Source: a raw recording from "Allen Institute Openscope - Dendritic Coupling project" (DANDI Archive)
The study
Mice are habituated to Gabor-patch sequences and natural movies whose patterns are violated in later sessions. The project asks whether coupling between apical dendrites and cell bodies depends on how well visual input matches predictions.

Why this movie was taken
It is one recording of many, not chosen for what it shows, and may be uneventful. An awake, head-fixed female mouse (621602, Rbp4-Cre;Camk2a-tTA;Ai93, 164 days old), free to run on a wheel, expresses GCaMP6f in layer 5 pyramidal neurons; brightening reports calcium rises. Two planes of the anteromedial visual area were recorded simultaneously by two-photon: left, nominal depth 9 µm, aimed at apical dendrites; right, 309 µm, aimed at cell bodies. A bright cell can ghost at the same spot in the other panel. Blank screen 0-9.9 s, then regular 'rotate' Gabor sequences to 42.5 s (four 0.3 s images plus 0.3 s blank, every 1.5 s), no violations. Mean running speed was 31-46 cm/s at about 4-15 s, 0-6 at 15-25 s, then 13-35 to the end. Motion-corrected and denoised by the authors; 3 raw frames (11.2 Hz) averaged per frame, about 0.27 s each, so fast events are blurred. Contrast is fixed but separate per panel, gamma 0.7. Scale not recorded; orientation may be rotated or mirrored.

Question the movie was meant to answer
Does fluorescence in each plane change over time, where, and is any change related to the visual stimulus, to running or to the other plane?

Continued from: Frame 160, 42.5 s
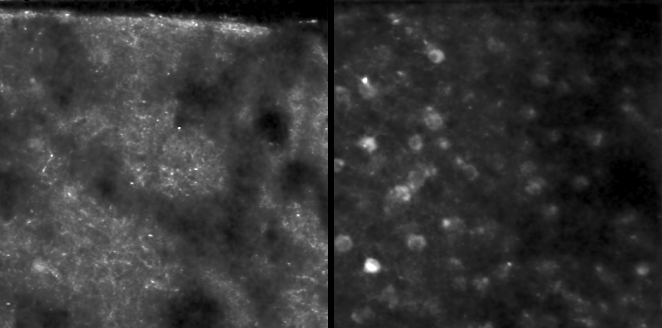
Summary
Layer 5 pyramidal cells receive input at both the soma and a tuft near the pia, where spikes and synaptic or local dendritic events raise calcium. Here GCaMP6f reported sparse activity, relayed among small groups of cells. Both planes were busiest in the first four seconds, on the blank screen. Somata brightened within one or two steps (0.5, 1.6, 4.0, 5.1 s), probably with bursts, then cleared over about one to several seconds. Gabor sequences from 9.9 s brought no visible plane-wide response. New firing was sparse both during fast running (about 9-15 s) and at rest (20-25 s). Several cells lit together by 26.2 s, after running resumed. Some firing was prolonged: the left-hand cell stayed active from 27.8 to about 34 s and returned near 37.2 s, and a lower soma burst at 39.1 s and again at 41.2 s before clearing. Near the pia, short segments and points, probably tuft branches, flickered throughout, with broader episodes at 1.6-1.9, 15, 18 and 35.6 s.

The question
Partly. Fluorescence clearly changes in both planes: in individual somata and compact spots in the deep plane, and in scattered segments within a steadier felt near the pia. No stimulus effect is shown: similar turnover preceded the Gabors, and abrupt rises in either plane did not cluster at any phase of the 1.5 s sequence, though averaging and saturation could hide weak responses. No consistent running effect is shown either: activity was high before running, low during the fastest running and at rest, and higher in the second run. Some events in the two planes coincided (1.6 s), but deep cells ghost into the superficial plane at roughly 15-20% of their signal and no dendrite was traced to its soma. The joint brightening at 34.5 s is not coupling: it was equal in tissue, vessel shadows and the empty margin, so it was added light. Coupling is neither shown nor excluded.

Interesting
1. The same tuft segments return together. Three separated segments lit at 0.0 s lit together again at 15 s, and a pair lit from 15.5 to 18 s did so at 35.1 s, without bright deep matches. They could be branches of one cell, as whole-tuft events are usual in V1 (PMC6974354), or share feedback input. I am confident of the repeats, not of the source. Sparse labelling with volume tracing, then silencing long-range inputs, would separate these.

2. The process beside the upper ring-shaped soma rose about three times as much as the soma at 28.4 s, but less than it at 34.3 s. It lost signal faster than the soma only after the second event. Either the two compartments are driven unequally or they belong to different cells. Confidence is low. Tracing the process through a volume, then imaging during evoked spikes, would decide.

3. Near the lower right soma, a superficial point brightened at 34.0-34.3 s, before the soma's jump at 34.5 s. It is too bright for a ghost, so a tuft event leading its soma is possible, but this is one event and the link is unproven. Faster simultaneous imaging of a traced cell over many events would test the order.

